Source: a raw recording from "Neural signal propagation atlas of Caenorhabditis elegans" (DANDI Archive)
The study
The authors activate single head neurons one at a time with a cell-sized two-photon spot, usually about every 30 s, while imaging calcium across the head, to measure how activity passes between neurons and compare this with the anatomical wiring.

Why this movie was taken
It is a short excerpt of one recording among many (113 wild-type-background animals), collected to sample many neuron pairs; it was not chosen for what it shows. Worm 85 is a young adult, strain AML462, immobilized but awake, with nuclear GCaMP6s (brighter = more calcium) and the light-activated actuator GUR-3/PRDX-2 throughout its neurons. Left: fluorescence. Right: dF/F against the first 7 s, orange up, blue down, saturating at ±74%, each frame averaged with the one before. Each frame is a maximum projection of about 25 planes, so depth is lost; 2 volumes/s, 0 to 58.99 s. Pulses: ASJL 7.3-7.8 s (ring 46% from left, 42% from top of each panel); ASKL 45.7-46.2 s (36%, 29%). The ring appears 3 s before a pulse and is red during it. A flash only during a pulse may be laser artefact. No motion or bleaching correction; movement gives paired orange and blue edges. Scale not recorded; the view may be rotated or mirrored.

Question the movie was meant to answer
Does calcium change in the targeted neuron or in other neurons after each pulse, and if so where, when and in which direction?

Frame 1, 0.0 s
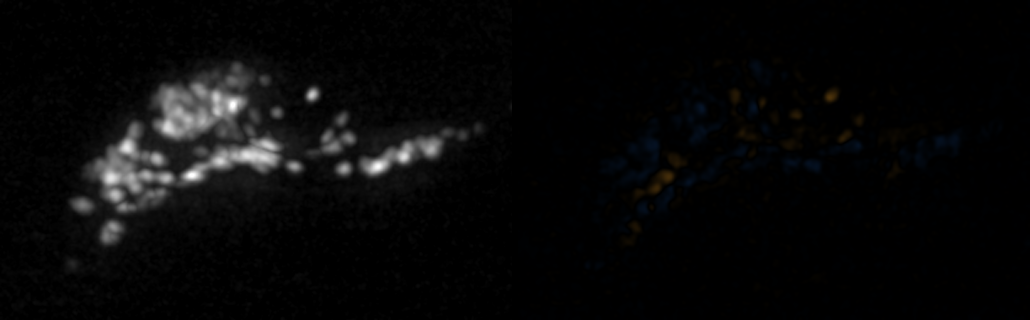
The worm's head nervous system is at rest but awake, before any stimulus. Each bright spot is a neuronal nucleus holding GCaMP6s, so the axons and synapses of the nerve ring stay dark even though the neurons communicate there. From the layout and the two target sites, the head tip is probably at the left and ventral side below: a forward group of nuclei, then a dense cluster that probably includes the lateral ganglion, with a ventral row leading back to a chain that is probably the retrovesicular ganglion and start of the ventral cord.

*C. elegans* neurons mostly signal with graded potentials. Depolarization opens voltage-gated calcium channels, and nuclear calcium follows with a lag. Signals pass through chemical synapses, gap junctions and released neuropeptides. Light acting on GUR-3/PRDX-2 should depolarize ASJL, then ASKL, two amphid sensory neurons, testing which partners follow.

Calcium is now near baseline everywhere, with only faint, mixed deviations. A few anterior ventral nuclei and one isolated nucleus behind the dense cluster sit slightly high, which could be spontaneous activity or a small displacement. Because this period is itself part of the reference, small deviations are expected, and ongoing activity may later mimic a response.

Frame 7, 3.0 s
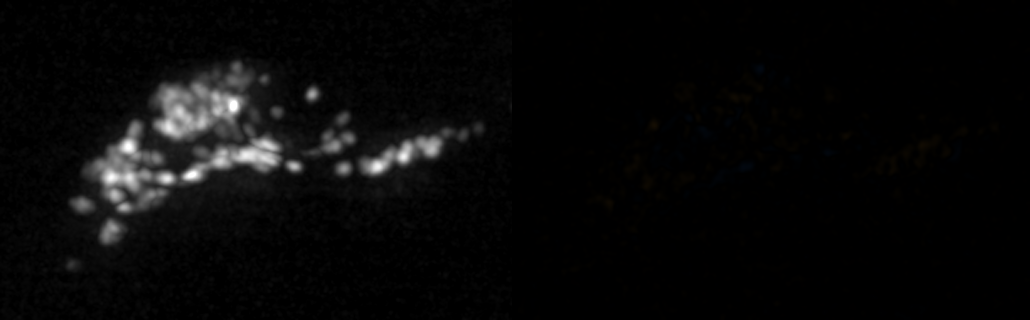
The head network is largely quiet before any stimulus, but not silent. In the dense cluster, the middle nucleus along the ventral edge starts about 16% below its average for the reference period and climbs back to that average by 3.0 s, while the anterior neighbour of the brightest nucleus starts about 15% high and begins to fall. Opposite slow drifts in neurons that receive no light could be weak spontaneous activity, though changes this small need longer to be sure.

The deviations at the start, in the anterior ventral nuclei and the isolated posterior nucleus, mostly fade within half a second, and similar ones return briefly around 1.5 and 2.5 s. Nuclear GCaMP6s usually takes seconds to decay, and the nuclei hold their positions to within a few percent of their width. This flicker is therefore probably depth sampling that differs slightly between sweeps. It averages roughly 10% and sets the level that a single-volume change must exceed.

The brightest nucleus, at the posterior edge of the dense cluster, stays bright throughout. This could mean steady high calcium or simply more GCaMP6s. The ASJL target lies just ventral to it, among dim nuclei that hold steady, so ASJL probably starts from a low, stable baseline, though its bright neighbour could contaminate the signal.

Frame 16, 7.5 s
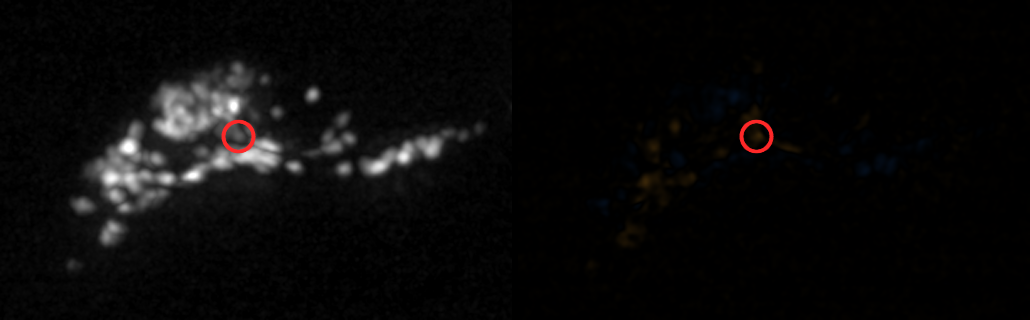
ASJL is now receiving its light pulse, which should activate GUR-3/PRDX-2, depolarize the cell and let calcium in. Its nucleus, near baseline at 7.0 s, is about 50% brighter in this volume, clearly above its own earlier flicker. The change coincides with the laser, so it could be early calcium entry or laser artefact; the bright neighbour is unchanged, which makes spill unlikely. Only a rise that persists after the pulse would show that ASJL responded.

Spontaneous activity is already visible before the light. The middle ventral-edge nucleus of the dense cluster stands about 10 to 20% above baseline between 4.5 and 6.5 s and has mostly fallen back by 7.0 s, while the anterior neighbour of the brightest nucleus sinks to about 15% below. These changes last seconds and run in opposite directions, as expected of neurons rather than noise.

The anterior ventral nuclei behave differently: their adjacent rises and falls at 4.0 s have rearranged by 5.0 s without a matching head shift, so this is probably uneven depth sampling. They are slightly high again now, but some of this was present at 7.0 s, so I would not call it signalling from ASJL.

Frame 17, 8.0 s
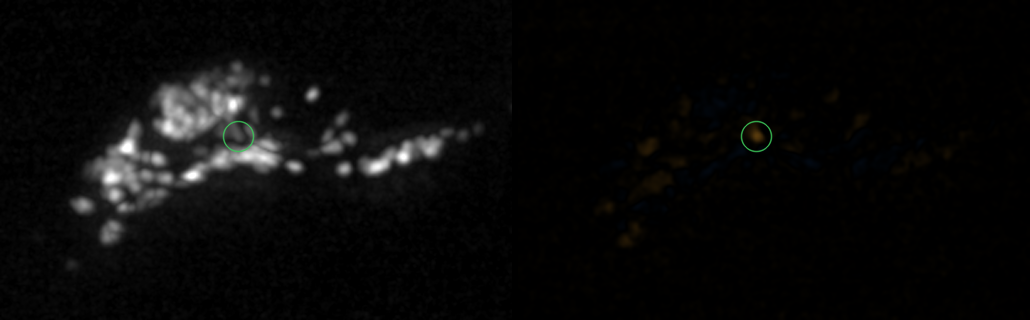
ASJL is probably beginning to respond. The rise at its nucleus has strengthened just after the pulse ended and is now the clearest local increase in the head. Because each dF/F frame averages two volumes, a flash confined to 7.5 s would look about equally strong in both frames. The increase therefore implies that the 8.0 s volume is itself brighter than the one before the pulse, which favours calcium entry through GUR-3/PRDX-2 depolarization over laser artefact alone. The nucleus remains dim, though, and its outline has shifted slightly, so movement could contribute. The bright neighbour shows no matching rise, which makes spill from it less likely. Persistence over the next seconds is still needed.

No other neuron clearly follows yet. The anterior ventral nuclei remain slightly high in a patchy pattern that began before the pulse, and weak decreases persist in the dense cluster, all within the earlier flicker. Any partner may lag or respond too weakly to detect.

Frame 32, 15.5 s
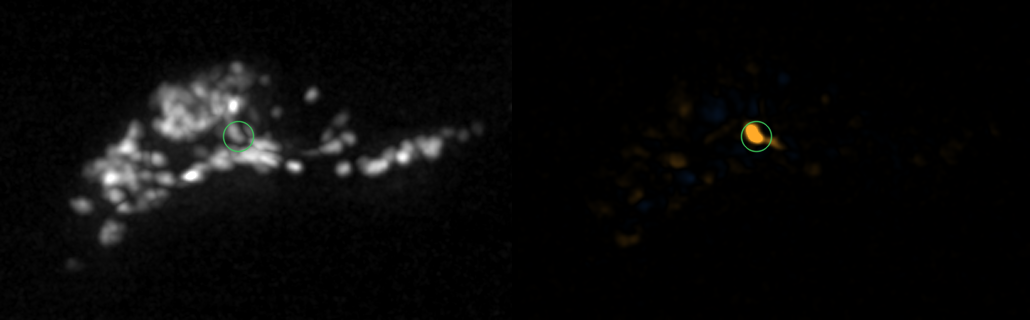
ASJL has now clearly responded. The early signal at 7.5 to 8.0 s sank to about 10% above baseline at 8.5 s; calcium then rose steeply from 9.0 s, passed half its maximum near 9.5 s, and has held at almost four times its starting brightness from about 11 to 15.5 s. The rise fills the whole elongated nucleus with no matching decrease beside it, and it long outlasts the laser, ruling out artefact or displacement. The dip at 8.5 s leaves the first signal ambiguous: laser artefact or a small early calcium entry.

The delay of about 2 s may reflect slow build-up through GUR-3/PRDX-2, a peroxide-sensing pathway, plus calcium's lag in reaching the nucleus. The plateau could be continued depolarization or slow clearance.

A narrow nucleus beside ASJL's posterior-ventral edge, at the front of the posterior ventral row, begins rising between about 11 and 13 s and is about 45% above baseline by 15.5 s. It starts later than ASJL and is still climbing while ASJL is flat, so spill is unlikely and a neighbouring neuron is more probable, although ASJL's own cytoplasm is not excluded. This is a candidate follower, but one trial cannot separate transmission from coincidence. No distant partner clearly follows.

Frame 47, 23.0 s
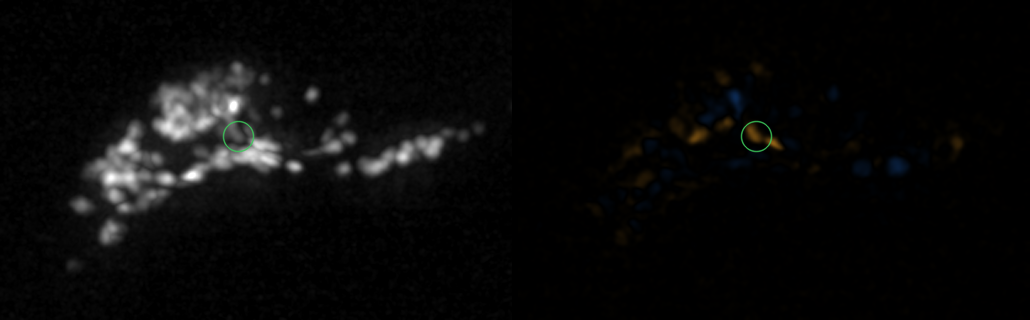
ASJL is returning toward rest. Its calcium begins to fall at about 16 s, reaches half its peak near 20 s and is still about 90% above baseline at 23.0 s. Depolarization has probably waned, with pumps clearing calcium and slow GCaMP6s unbinding stretching the decay. The narrow nucleus behind it keeps rising while ASJL falls, peaks near 19.5 s about 70% above baseline, and remains about 55% up. That separate time course makes it a neighbouring neuron more probably than spill, and a candidate follower of ASJL.

Elsewhere, the network starts to change. Two nuclei in the ventral chain dim from about 15 s and are roughly 20 to 25% down, while a more posterior nucleus of the chain is raised. In the dense cluster, the anterior neighbour of the brightest nucleus falls by about a third, as the middle ventral-edge nucleus climbs from 18.5 s to nearly 50% above baseline and the posterior one rises more slowly. The brightest nucleus itself barely changes.

The head drifts by only a few percent of a nuclear width, far too little for changes this large, so these are probably real calcium changes. The opposing pair in the dense cluster already moved in opposite directions before the pulse, so ongoing activity explains them at least as well as ASJL.

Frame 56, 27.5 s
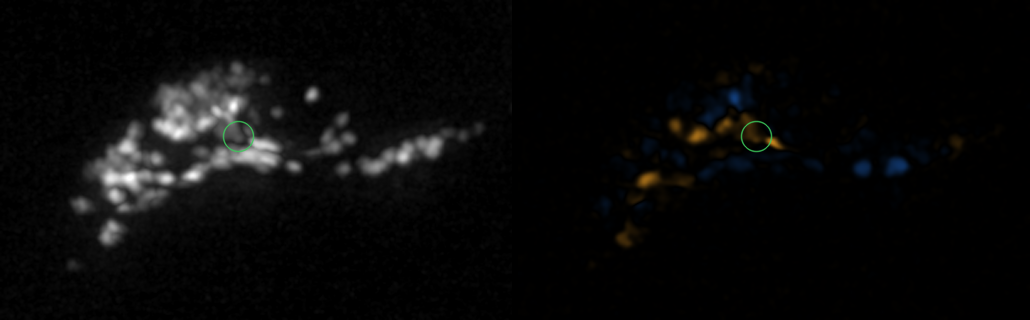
ASJL continues to recover but has not finished: its calcium falls from about 90% to about 45% above baseline by 27.5 s, some 20 s after the pulse. The narrow nucleus behind it declines more slowly and is still about 40% up. Its rapid dips and returns, as at 26.0 and 27.5 s, ride on that smooth decline and match the depth-sampling flicker rather than calcium.

The network change deepens. The two ventral-chain nuclei reach about 33 and 40% below baseline, in place, so a real calcium decrease is the likely reading; they could be inhibited or spontaneously quieter. From about 24 s nuclei in the ventral row begin to dim as well, by roughly 15%.

In the dense cluster, the ventral-edge nuclei climb together, the middle one to about 75%, the posterior to 55% and the anterior to 35% above baseline, while the anterior neighbour of the brightest nucleus falls to about half its starting signal. Opposing activity in two sets of neurons now explains this better than movement. An anterior ventral nucleus flickers strongly, from baseline to about 67% up at 27.5 s, but around a level that has risen slowly to about 30%, so part of its increase is probably real activity.

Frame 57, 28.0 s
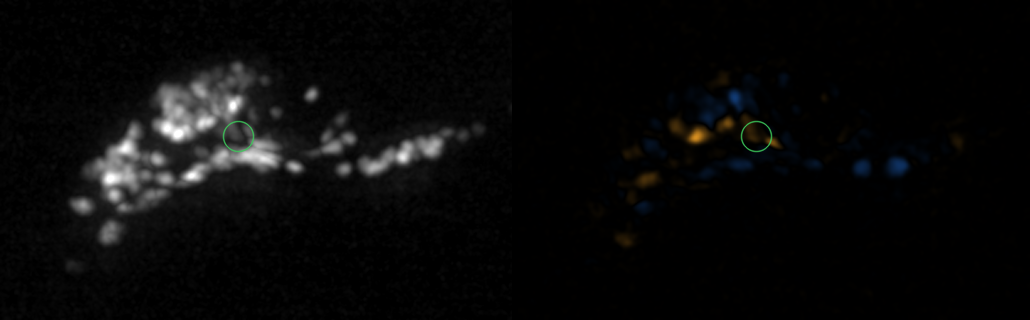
The head circuit continues its slow change without any new neural event in this half-second. The anterior ventral nucleus that flared at 27.5 s drops back almost to baseline, and a small nucleus anterior and ventral to the brightest one almost vanishes. Nuclear GCaMP6s cannot report such losses this fast. The head itself has shifted by only about 2% of a nuclear width, so neither a twitch nor signalling is needed: successive depth sweeps probably caught these nuclei at different planes.

The slower signals carry the biology. ASJL's nucleus remains above baseline and is still clearing calcium. The narrow nucleus behind it looks dimmer in this sweep, but its underlying decline is slow.

The ventral-edge nuclei of the dense cluster stay clearly raised, opposite the deep decrease in the anterior neighbour of the brightest nucleus. The two ventral-chain nuclei remain low and in place. These changes have lasted seconds, which still favours calcium.

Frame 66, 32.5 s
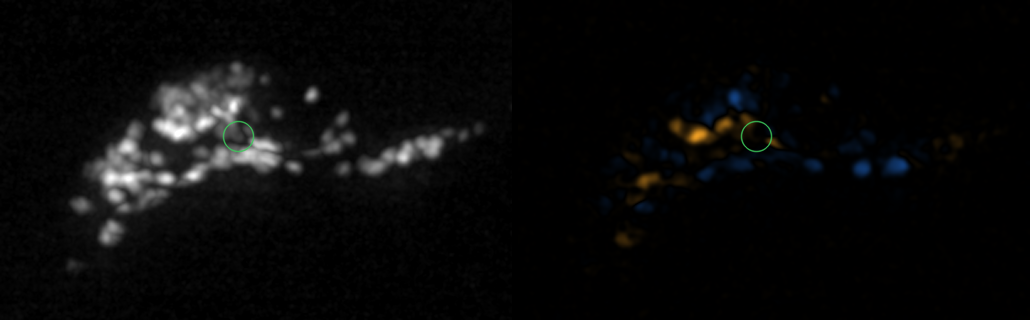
ASJL has nearly returned to rest: its nucleus is only about 15% above baseline at 32.5 s, 25 s after the pulse, and the narrow nucleus behind it has fallen to about 25%.

The head circuit is nevertheless not back in its starting state. Along the ventral edge of the dense cluster, the middle nucleus has nearly doubled its signal, the posterior one is about 75% up and the anterior about 45% up. Opposite to them, the anterior neighbour of the brightest nucleus is about 53% down, and the two ventral-chain nuclei are about 45% down. Ventral-row nuclei, including the one at its posterior end, have dimmed by about a quarter since 24 s. The brightest nucleus itself is only about 14% down.

Changes this smooth, large and opposed are best read as neurons shifting activity together. In other immobilized worms, forward-active neurons are negatively correlated with reverse-active ones, and this signal reaches the ventral cord (PMC7014571). A similar command-state change is a reasonable guess here, though no cell is identified. The slow build-up, which began more than 7 s after the pulse, does not establish a link to ASJL. The anterior ventral nuclei keep flickering because of depth sampling. These changes will be the background for the ASKL pulse.

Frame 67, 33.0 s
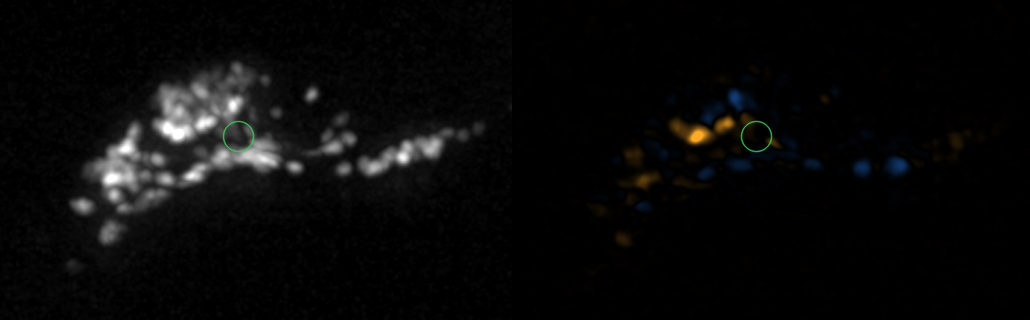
The head circuit holds its altered state, with no new signalling in this half-second. The small nucleus anterior and ventral to the brightest one nearly disappears, as it did at 28.0 s, while neighbours in the anterior ventral group and posterior ventral row brighten and dim in opposite directions. Calcium leaving so many nuclei this fast is unlikely with GCaMP6s, and the head shifts by only about 2% of a nuclear width. The same nucleus fading and returning in place points to depth sampling that differs between sweeps, not a twitch.

The ventral-edge nuclei of the dense cluster remain strongly raised, and their steady climb over many seconds favours sustained calcium activity. The anterior neighbour of the brightest nucleus stays at roughly half its starting signal.

The decreases along the ventral row look weaker in this sweep, but beneath the flicker they are still deepening slowly, so a shared drop in activity remains the better reading. The two ventral-chain nuclei remain low, and ASJL stays near baseline.

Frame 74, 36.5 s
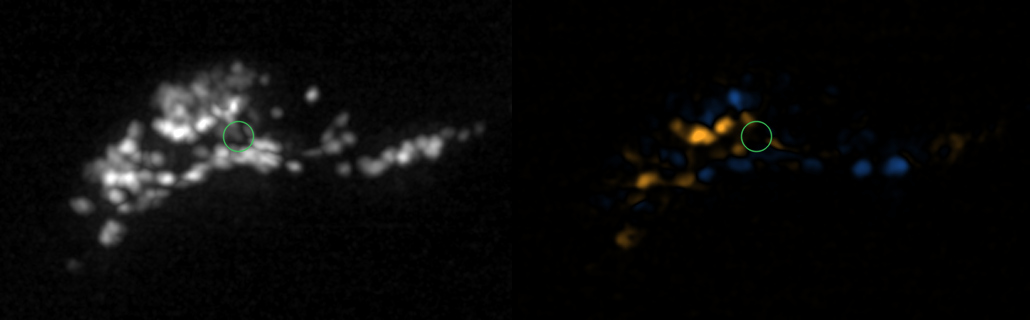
The head circuit reaches the height of its altered state, with ongoing activity rather than a new evoked response. Along the ventral edge of the dense cluster, the middle nucleus is at about twice its starting signal, the posterior one is about 90% up after peaking near 34 s, and the anterior one remains about 40% up. The anterior neighbour of the brightest nucleus is at its lowest, about 55% down. The mirror-image time courses favour opposing calcium changes over a tissue shift.

A small nucleus just anterior and ventral to ASJL, until now near baseline, starts a steep rise at about 35 s and is roughly 50% up by 36.5 s. ASJL is near baseline and its pulse was almost 30 s ago, so this is more likely spontaneous than evoked.

The anterior ventral nuclei fall back by 33.5 to 34.0 s and rise again at 36.0 to 36.5 s. These swings are too fast for calcium and come without a matching head displacement, so they are probably depth sampling again.

The two ventral-chain nuclei have levelled at about 45 to 50% below baseline, a sustained decrease of unknown cause.

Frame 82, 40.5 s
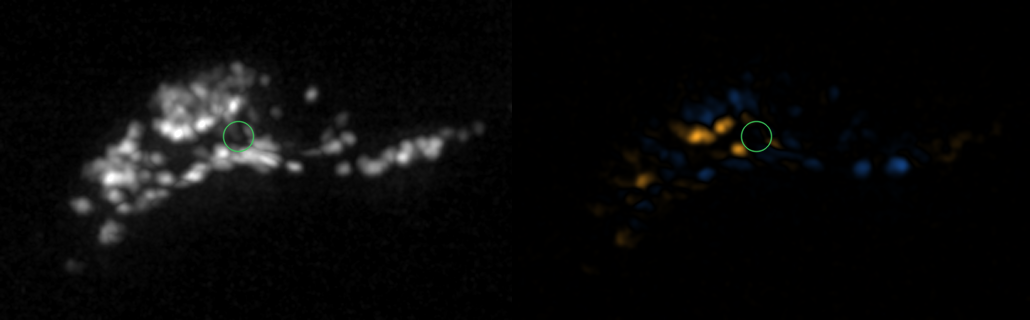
The altered state begins to reverse in the dense cluster. The middle ventral-edge nucleus peaks near 37 s at about twice its starting signal and is slightly lower by 40.5 s, while the posterior one falls from about 90 to 70% up. Over the same seconds the anterior neighbour of the brightest nucleus recovers from 55 to just under 40% below baseline. That shared turning point, in opposite directions, strengthens the case that these neurons are linked in activity. Weak decreases just dorsal to the raised nuclei broaden, close to the ASKL target, so some other neurons there may be quietening.

The small nucleus anterior and ventral to ASJL continues its steep rise and reaches about 80% above baseline by 40.0 s. This is a strong calcium increase in an otherwise stable place, not a shift, but it comes about 30 s after the pulse with ASJL back at baseline, so spontaneous activity is more likely than transmission.

The anterior ventral nuclei fade by 39.0 s, return together at 40.0 s and fade again, too fast for calcium; depth sampling explains this without movement. The two ventral-chain nuclei stay low.

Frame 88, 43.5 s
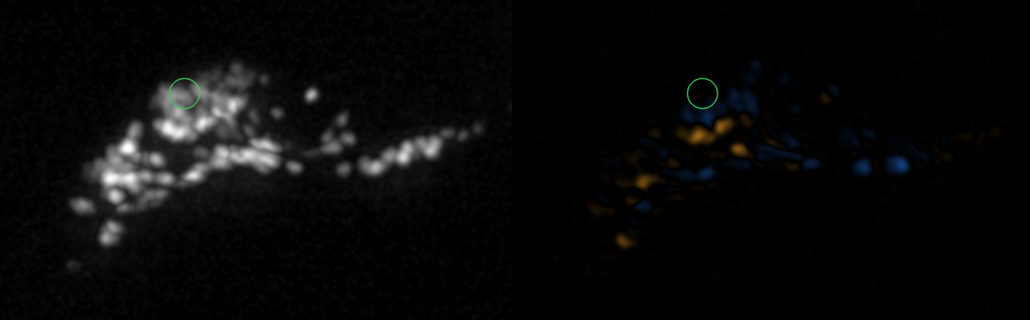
The head network is partly back from its altered state as ASKL comes up for stimulation. ASKL's nucleus lies in the anterior dorsal part of the dense cluster, where signal stays near baseline, about 10% below at 43.5 s, giving a steady starting point.

Along the cluster's ventral edge, the middle nucleus falls to about 70% and the posterior one to about 55% above baseline, and the anterior one has nearly recovered. The anterior neighbour of the brightest nucleus has recovered to about 26% below. Their mirrored return supports a real calcium decline. Superimposed on it, raised nuclei across the head brighten together at 42.0 s and dim by 43.0 s; such a fast common swing is more probably depth sampling than synchronized activity.

The small nucleus anterior and ventral to ASJL has passed its peak and is still about 60% up, so its calcium rise is well supported. A nucleus toward the front of the ventral row, steady until about 38 s, is now about 20 to 25% down, joining its already dim posterior neighbour. The two ventral-chain nuclei remain low.

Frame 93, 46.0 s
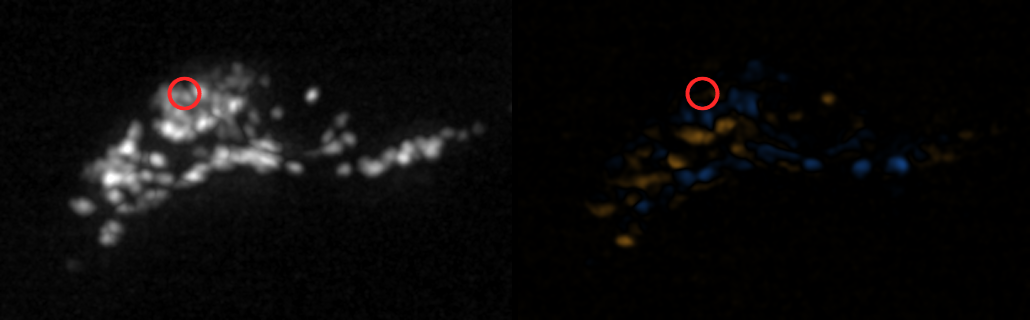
ASKL is now receiving its light pulse, but it shows no clear calcium response yet. Its nucleus stays slightly below baseline through 45.5 s and is only about 10% above it at 46.0 s, within earlier flicker. A small bright spot at the target's posterior edge was also there at 45.0 s, before the pulse, so I would not call it activation. ASJL took about 2 s to rise clearly, so silence here does not mean ASKL failed to respond.

The anterior ventral nuclei, a nucleus just behind them and the isolated posterior nucleus brighten at 46.0 s. Several had dimmed at 45.0 s and recovered from 45.5 s, before the light, and all have flickered like this since the start, so depth sampling explains it better than transmission; scattered laser light could add to it.

The small nucleus anterior and ventral to ASJL looks weaker in this sweep, but its underlying signal is still about 45 to 50% up, so it remains a real, slowly declining calcium rise. The ventral-edge nuclei of the dense cluster stay about 55% up and the two ventral-chain nuclei stay low.

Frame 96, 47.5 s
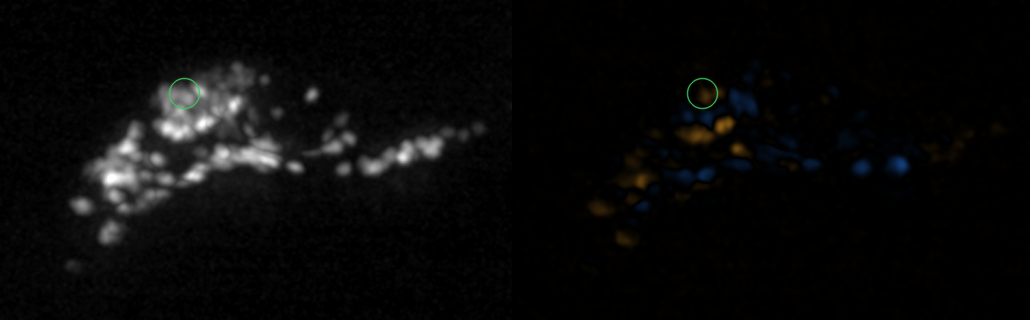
ASKL is starting to respond. Its nucleus rises about 15% above baseline at 47.0 s and 37% at 47.5 s, from about 10% below before the pulse. A signal that grows for over a second after the light has ended is hard to explain by laser artefact, and the slow start resembles ASJL's, fitting gradual activation through GUR-3/PRDX-2. The responding nucleus sits toward the posterior-ventral side of the target, within a nuclear width of the aim.

A second nucleus, at the posterior edge of the target, also brightens, by about 20% from 46.5 to 47.5 s. It lies beside ASKL, so the spot may have activated it directly, or it may be coupled to ASKL; its change is small and needs to persist.

No distant partner clearly follows yet. The nucleus just behind the anterior ventral group is back near baseline and the isolated posterior nucleus fades too, as expected of depth-sampling flicker. The small nucleus anterior and ventral to ASJL is still about half again as bright as at baseline. The ventral-edge nuclei remain raised and the two ventral-chain nuclei low.

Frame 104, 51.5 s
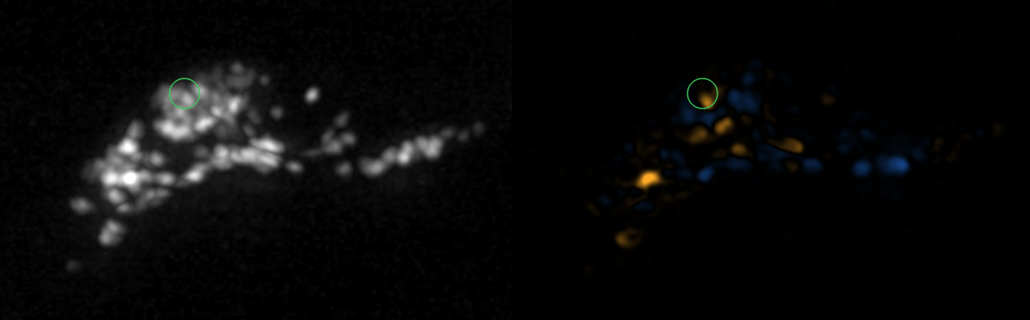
ASKL has clearly responded. Its nuclear calcium climbs steeply from 47.5 s, reaches about twice its starting brightness near 49.5 s, some 3.5 s after the pulse, and is still roughly 80% up at 51.5 s. The nucleus brightens in place, as expected of calcium let in through GUR-3/PRDX-2 depolarization. Its relative rise is about a third of ASJL's. It lies on the posterior-ventral side of the target, so a close neighbour being the source is not fully excluded. The nucleus at the target's posterior edge holds a smaller rise of about 25%.

Other neurons now change. The most dorsal nucleus of the posterior ventral row begins rising near 48 s and is about 50% up. An anterior ventral nucleus climbs from about 30 to 60% up, and its raw signal stops dropping back toward baseline from 51.0 s. Both follow ASKL's onset within a second or two, so they are candidate followers through synapses, gap junctions or peptides, but one trial cannot exclude spontaneous activity, and the anterior nucleus was already rising slowly after about 20 s.

The middle ventral-edge nucleus pauses its decline until about 50 s and then falls again; the anterior neighbour of the brightest nucleus dips to about 40% below and begins to recover. The two ventral-chain nuclei stay low.

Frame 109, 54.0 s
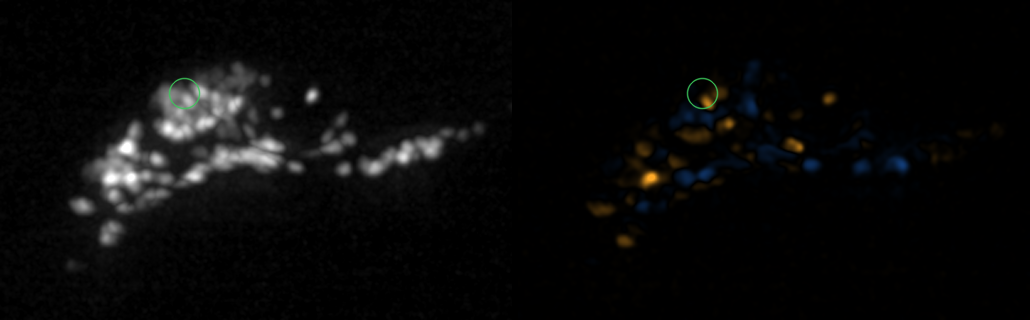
ASKL holds its calcium high through 54.0 s, about 8 s after the pulse, still roughly 85% above baseline. The nucleus stays in place without growing further, which supports a sustained response to GUR-3/PRDX-2. The nucleus at its posterior edge stays about 30% up with no sign of decay, so it is not simply spill from ASKL.

The anterior ventral nucleus is now about 80% up and has stayed high in every volume since 51.0 s. The dorsal nucleus of the posterior ventral row peaks near 54 s about 70% up. Both have risen smoothly over several seconds beneath the flicker, so real activity is likely, but one stimulus cannot separate delayed responses to ASKL from spontaneous firing. The isolated posterior nucleus, flat until about 50 s, may be starting a smaller rise.

In the dense cluster, the anterior neighbour of the brightest nucleus recovers quickly, to about 12% below baseline, as the middle ventral-edge nucleus keeps fading to about 35% up, again in opposite directions. Ventral-row nuclei stay about a third below baseline. The two ventral-chain nuclei remain low, the more anterior one slightly less so.

